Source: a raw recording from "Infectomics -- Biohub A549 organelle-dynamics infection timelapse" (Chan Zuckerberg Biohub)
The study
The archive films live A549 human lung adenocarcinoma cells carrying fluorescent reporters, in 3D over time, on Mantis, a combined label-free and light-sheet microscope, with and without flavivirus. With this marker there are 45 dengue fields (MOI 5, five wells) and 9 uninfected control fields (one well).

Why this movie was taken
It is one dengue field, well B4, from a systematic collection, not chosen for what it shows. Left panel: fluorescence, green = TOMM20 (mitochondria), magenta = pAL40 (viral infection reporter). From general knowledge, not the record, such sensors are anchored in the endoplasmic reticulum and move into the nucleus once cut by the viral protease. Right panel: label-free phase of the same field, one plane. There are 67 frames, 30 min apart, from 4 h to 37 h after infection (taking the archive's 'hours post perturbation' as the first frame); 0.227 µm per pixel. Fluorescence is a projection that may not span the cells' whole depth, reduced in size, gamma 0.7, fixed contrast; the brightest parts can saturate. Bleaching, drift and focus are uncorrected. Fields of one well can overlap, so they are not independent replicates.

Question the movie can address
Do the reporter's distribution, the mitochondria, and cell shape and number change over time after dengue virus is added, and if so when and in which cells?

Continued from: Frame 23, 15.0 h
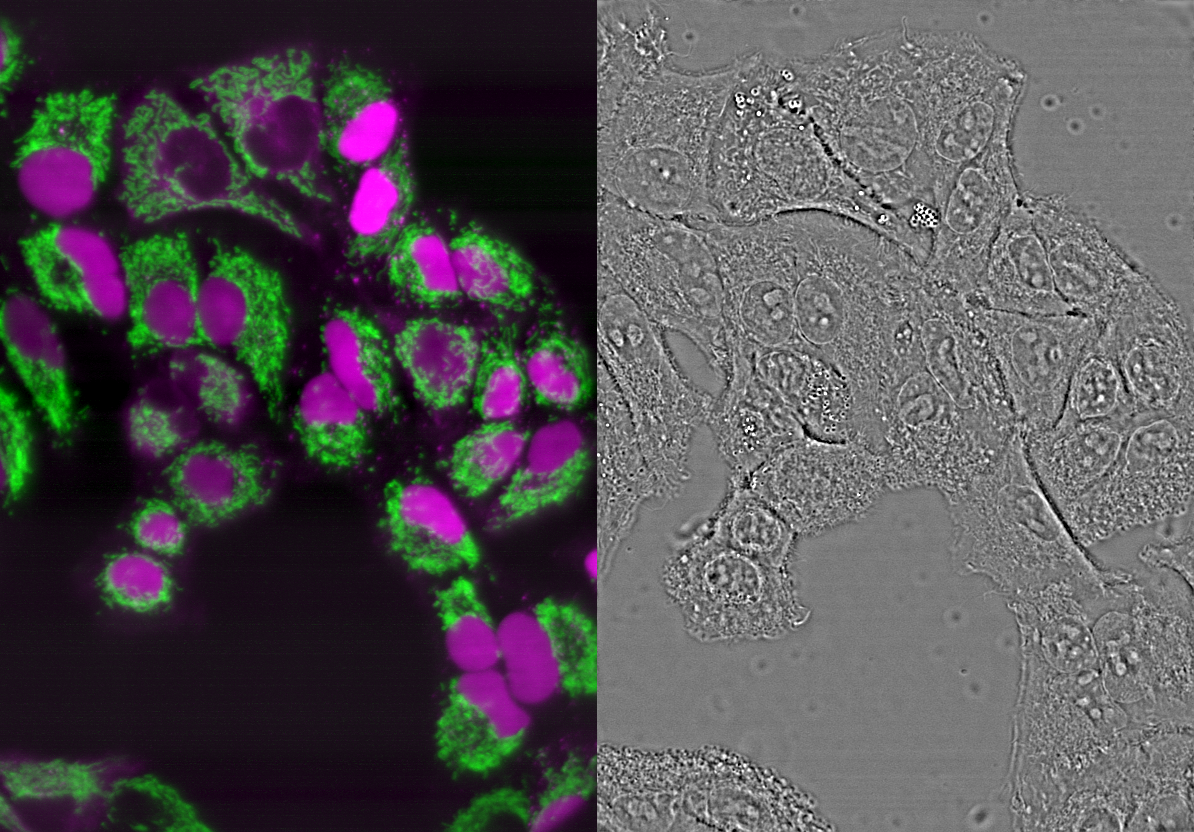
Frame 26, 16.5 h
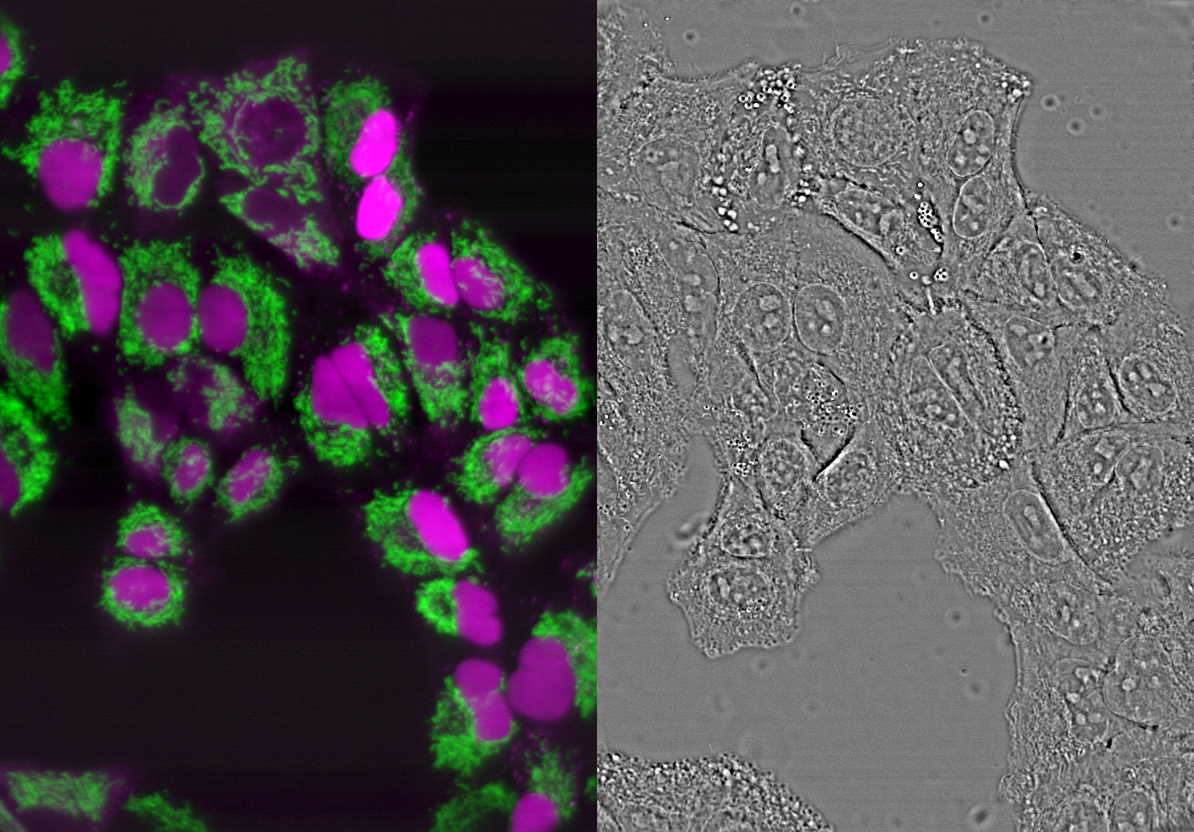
Two near-simultaneous divisions act as an internal control: a nucleus refills after mitosis only if the mother already held released reporter. The island-edge cell, with moderate nuclear reporter at 15 h, is already pinching in two at 15.5 h with that pool dispersed. By 16 h both daughter nuclei have regained signal, and they stay filled as the cells flatten. Going from an apparently intact nucleus to cytokinesis within about 30 min gives no sign of mitotic delay.

One of the two dark upper-island cells rounds up on retraction fibres at 15.5 h and yields two daughters by 16 h, yet both nuclei still exclude reporter. This lineage is probably uninfected or has little protease. Its mitochondria form short, curved threads in mitosis and longer ones in the daughters.

The abutting mid-island sister nuclei now press flat against each other, separated by a thin seam. Their mitochondria are no longer clearly separate, so a cleavage that regressed to leave one binucleate cell cannot be excluded; tight packing or overlap of the two sisters remains likelier.

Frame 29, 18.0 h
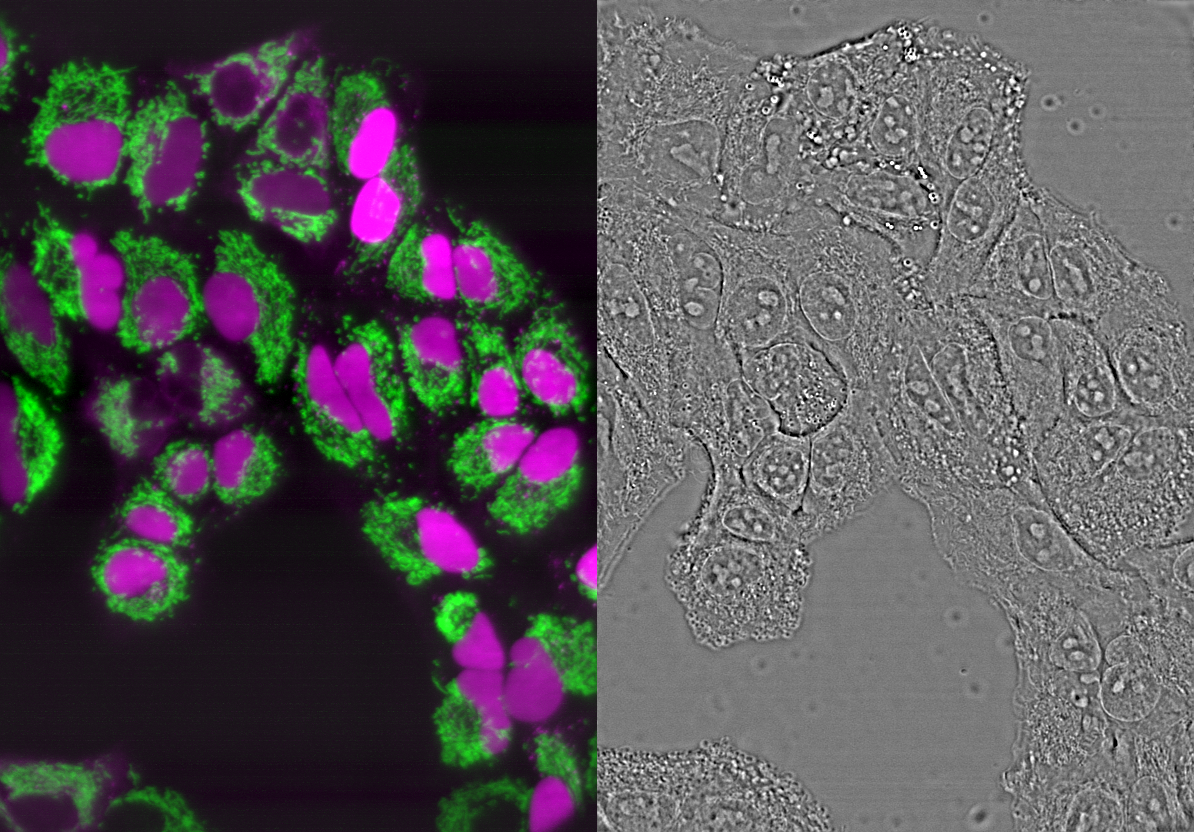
The second large dark-nucleus cell of the upper island divides. It still has an intact nucleus at 16.5 h, rounds up by 17 h with its mitochondria as separate curved threads, and is two daughters by 17.5 h. By 18 h both have respread, with threadlike mitochondria around nuclei that still exclude most reporter, so this mother probably held little released reporter.

The dark daughters born at 16 h now differ: their nuclei fill gradually from about 17 h and are modestly but evenly positive by 18 h. My reading of that lineage as probably uninfected therefore weakens. A slow rise after the nuclei re-formed fits late, low protease activity better than rapid recapture, though cell flattening or leak could contribute. The dim pair in the lower island still excludes reporter.

Several reporter-positive nuclei become more lobed or indented, often beside one-sided mitochondrial masses. Crowding or perinuclear remodelling could explain this; a viral cause is unproven. Interphase mitochondria remain networked.

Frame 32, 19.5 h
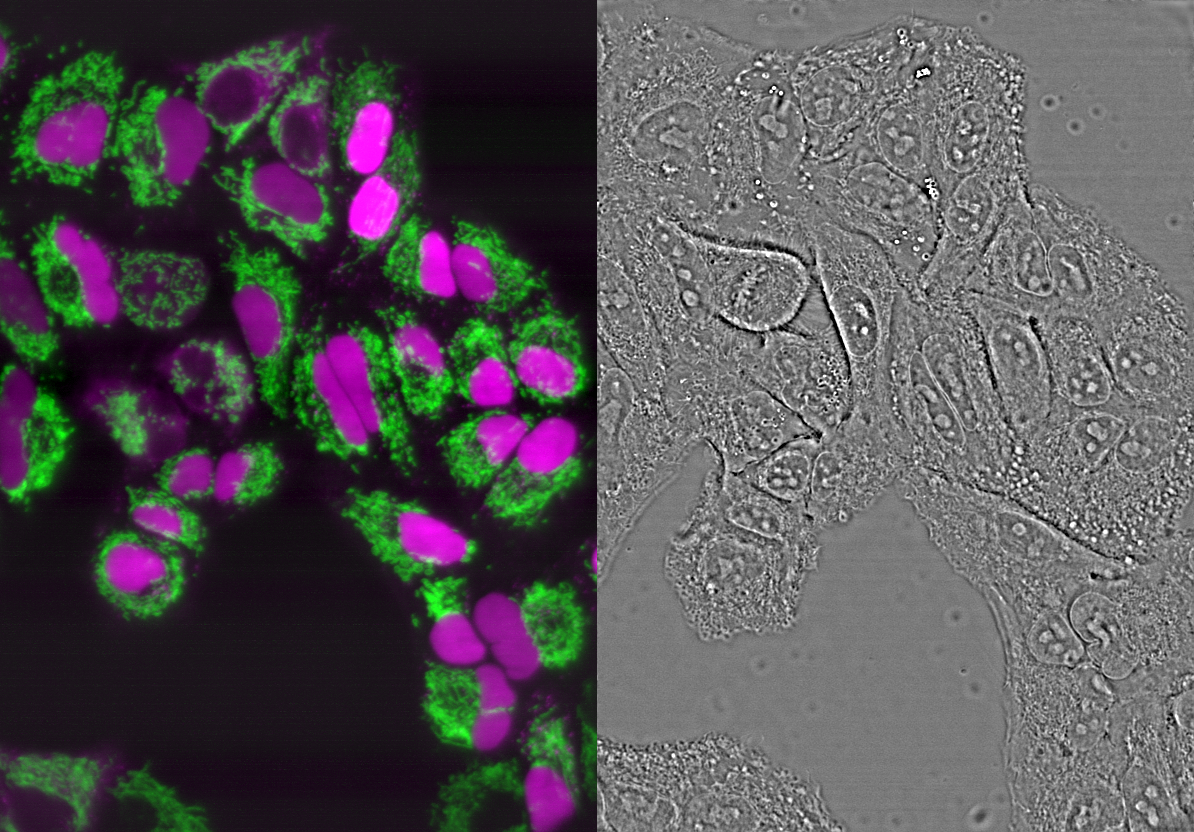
Infected-looking cells are still cycling: one interphase cell with moderate nuclear reporter in the upper-middle of the field keeps an intact nucleus at 19 h, yet by 19.5 h it is round, its reporter has dispersed, and a central band suggests chromosomes aligned at metaphase. Its mitochondria are scattered short pieces, so fragmentation here again tracks mitosis rather than reporter release.

The upper-island daughters born at 16 h become slightly stronger and stay evenly filled, which supports slow release. The pair born at 17.5 h still mostly excludes reporter, as does the dim lower pair.

Nuclear deformation becomes clearer. In the lower right of the field, a broad positive nucleus folds by 19 h into two lobes around a notch, while its mitochondria gather into a compact mass alongside. Because one cell does this without rounding up, it is not division. Pressure from perinuclear organelles, possibly virus-remodelled ER, or from crowding neighbours could bend it; ER is not labelled here. Elsewhere interphase mitochondria remain threadlike, without collapse or visible cell death.

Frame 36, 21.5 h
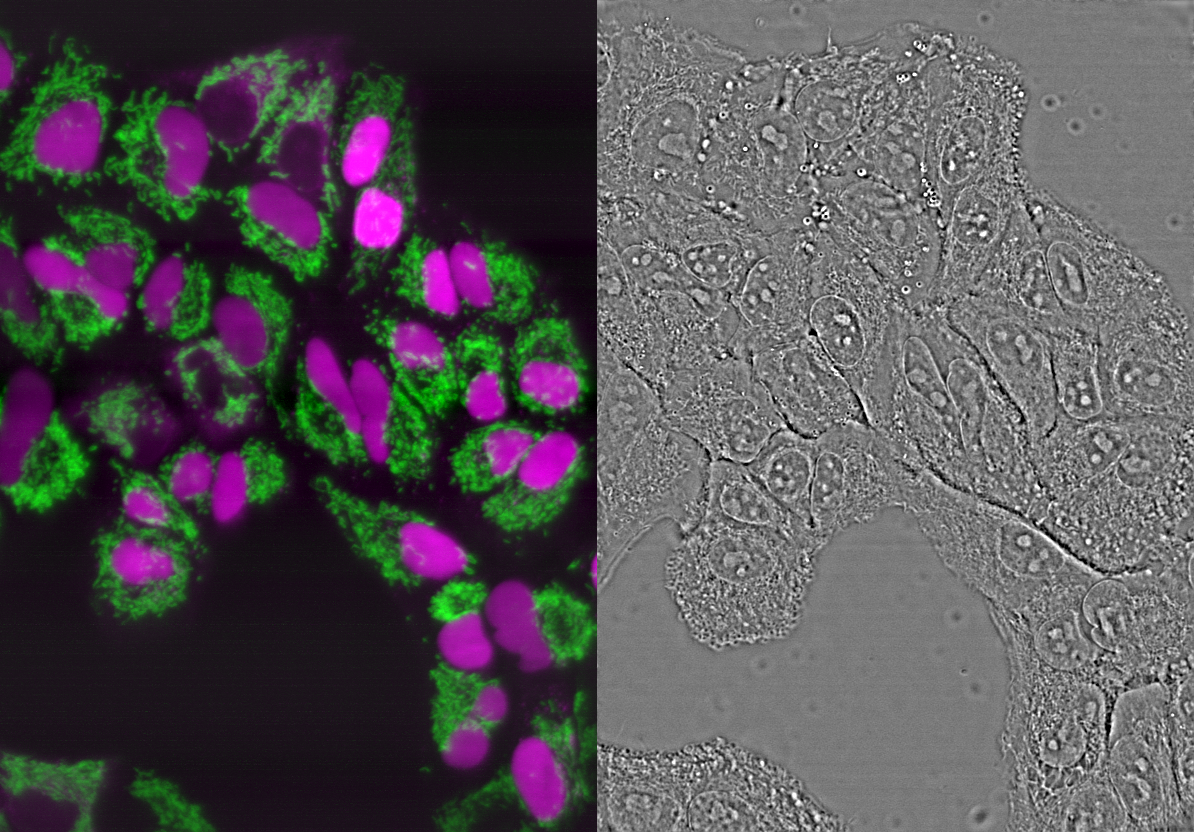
The cell in metaphase at 19.5 h finishes dividing, so a cell with released reporter again completes chromosome segregation without evident delay. It has two daughters by 20 h. Their nuclei are faint at first, clear by 20.5 h and only modestly stronger afterwards, a fast-then-slow course that fits recapture of the inherited pool followed by little new release. The daughters flatten as their short mitotic mitochondria become denser perinuclear networks, and one settles against the neighbour with the elongated nucleus.

The dark upper-island pair born at 17.5 h and the dim lower pair still exclude reporter, so infection or protease level probably remains uneven even between touching cells.

The abutting mid-island sister nuclei slide apart into a V, each with mitochondria on its outer flank, which favours two packed sister cells over a binucleate one. Near the lower right, another positive nucleus narrows into two unequal lobes with mitochondria across the waist. With no rounding, this looks like deformation, though overlapping nuclei are possible. Interphase mitochondria do not collapse.

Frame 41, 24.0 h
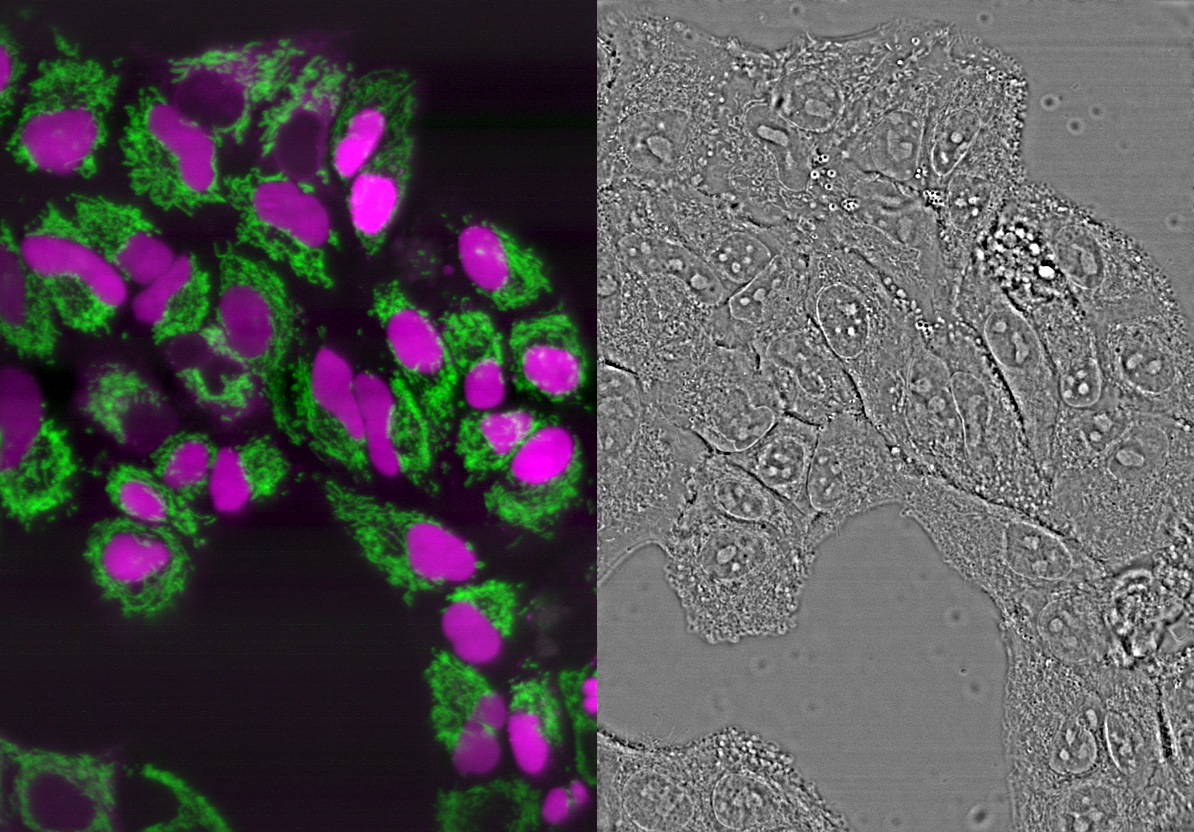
Reporter-positive cells begin to die, the first clear cell loss after many successful divisions. In the lower right of the field, the broad cell with the notched nucleus and compact mitochondrial mass, the old neighbour of the lone elongated cell, looks intact at 22.5 h; by 23 h it is a blebbing, refractile body that has lost almost all nuclear reporter and TOMM20 signal. At the right side, one of two touching sisters descended from the compartment-bearing cell that divided at 6 h follows between 23.5 and 24 h, leaving faint specks, while the other sister survives. Blebbing fits apoptosis, and signal loss within 30 min suggests that protein leaks out soon after, though remnants may lie outside the projected depth. Dengue-induced death is plausible but not shown by these cells alone. Other deformed positive nuclei survive, so deformation alone does not predict imminent death.

Infected-looking cells still cycle: a bright lower-right cell disperses its reporter by 22 h and has two refilled daughters by 23 h. Mitochondria in surviving interphase cells stay networked, and the dark upper pair and dim lower pair still largely exclude reporter.

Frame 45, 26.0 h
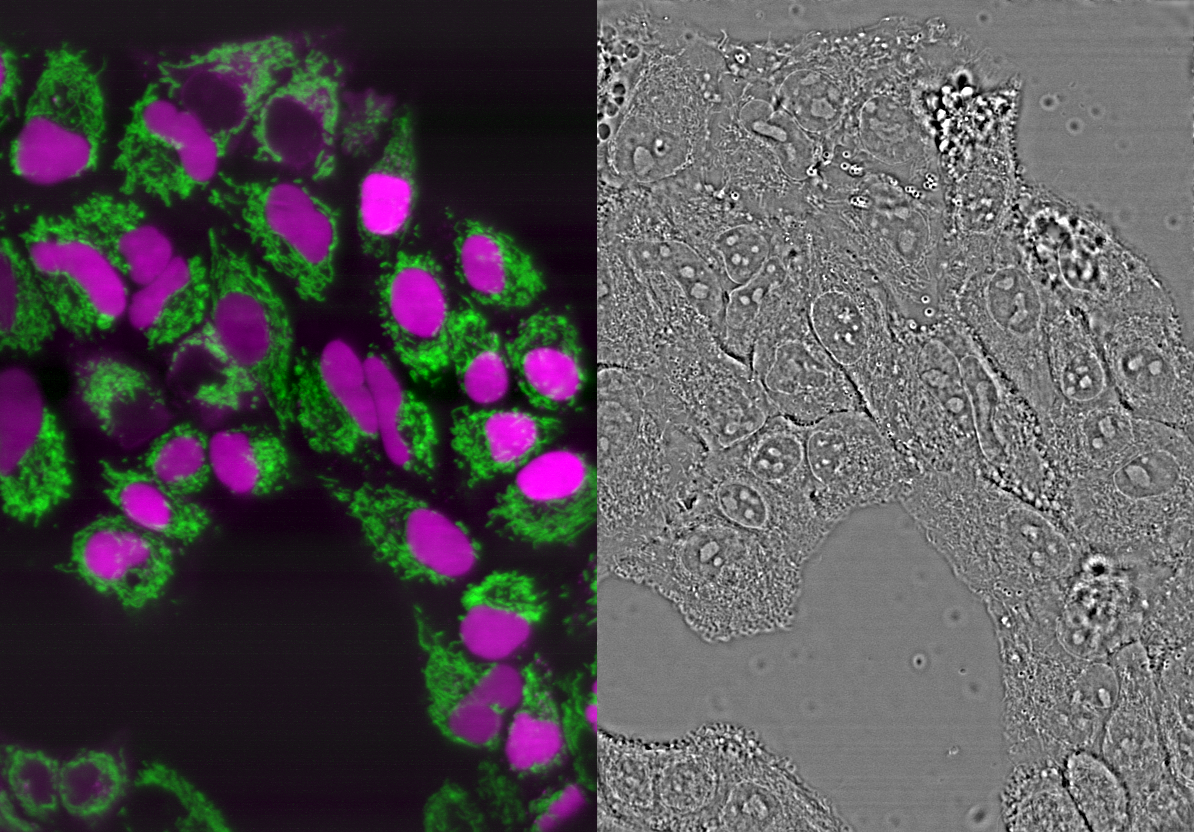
Death now takes another cell with strongly released reporter, while cells with little reporter keep dividing. At the upper right, the upper daughter of the teardrop cell, reporter-positive since about 8 h, stays intact through 25.5 h. By 26 h it is a blebbing, refractile mass without a nuclear pool, holding only faint reporter haze and TOMM20 remnants. This fits apoptosis, with reporter spilling from the nucleus into the blebs and perhaps leaking out. Its mitochondrial signal was already weak and hazy beforehand, perhaps from early damage or from lying outside the best focus. Its sister, which began filling at the same time, survives, so neither high reporter nor time since release sets the moment of death. The two older corpses shrink and shift against living neighbours, probably during extrusion.

At the upper-left edge a separate change begins: a cell cut by the field edge gains clear vacuoles by 24.5 h, which swell into a honeycomb by 26 h.

Two dark-nucleus cells divide. One, in the lower-left island, goes from an intact nucleus at 25 h to two daughters by 25.5 h; another, at the lower right, rounds by 25.5 h and appears divided by 26 h. The lower-left daughters still exclude reporter as mitochondria ring their nuclei. Other interphase networks persist.

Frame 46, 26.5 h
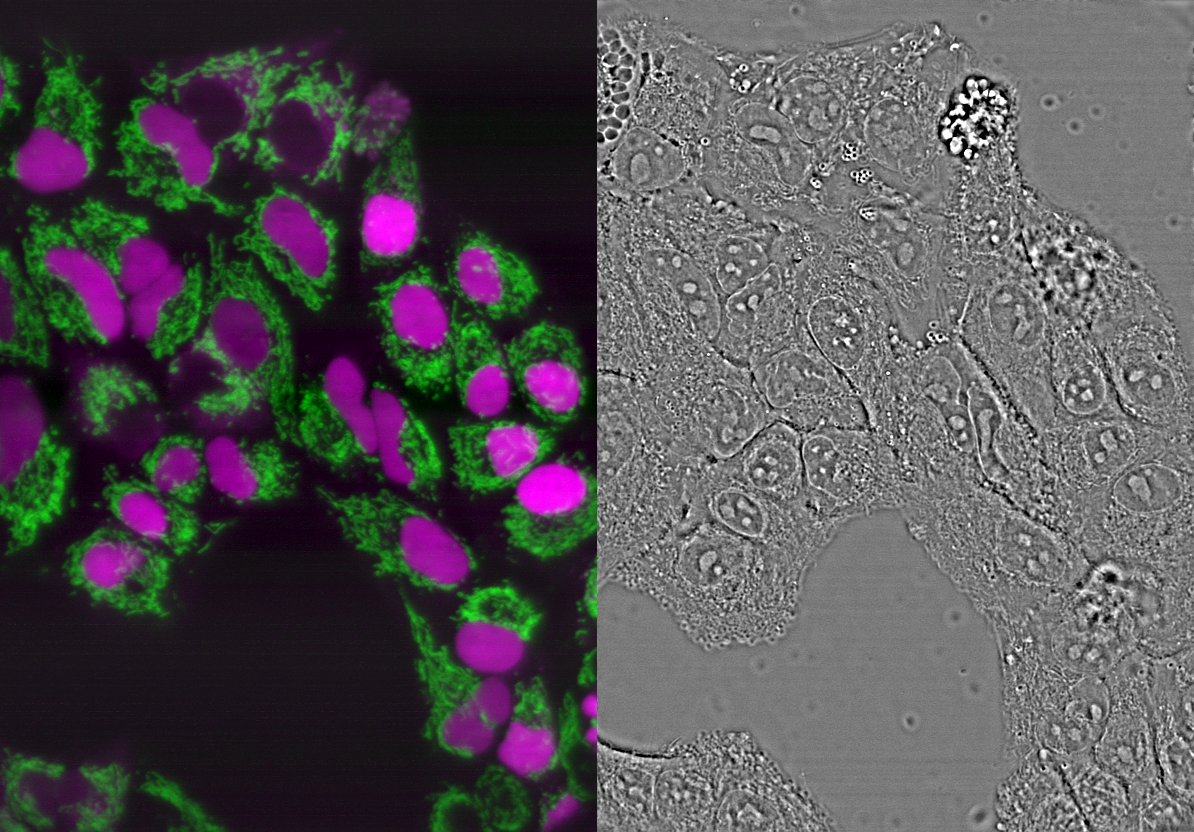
The cell that died at the upper right is now packing itself into a corpse. Its spread, blebbing mass draws together within 30 min into a compact, rounded cluster of refractile beads, as apoptotic cells do when actomyosin contracts them into blebs and apoptotic bodies. The cluster holds a diffuse reporter haze, somewhat stronger than at 26 h, so some protein is retained and any leakage is partial. Its bright sister survives, although its TOMM20 signal is also weak and hazy. The two older corpses look fainter and more broken up over living cells, but both markers dim slightly across the field here, so focus could explain this as well as disintegration.

The lower-right division is confirmed: two daughters now have mitochondria ringing nuclei that exclude reporter. The lower-left daughters flatten and their mitochondrial rings loosen into threads, also without nuclear filling, so both lineages probably held little released reporter. At the upper-left edge the vacuole honeycomb enlarges. Elsewhere, positive interphase cells keep their mitochondrial networks.

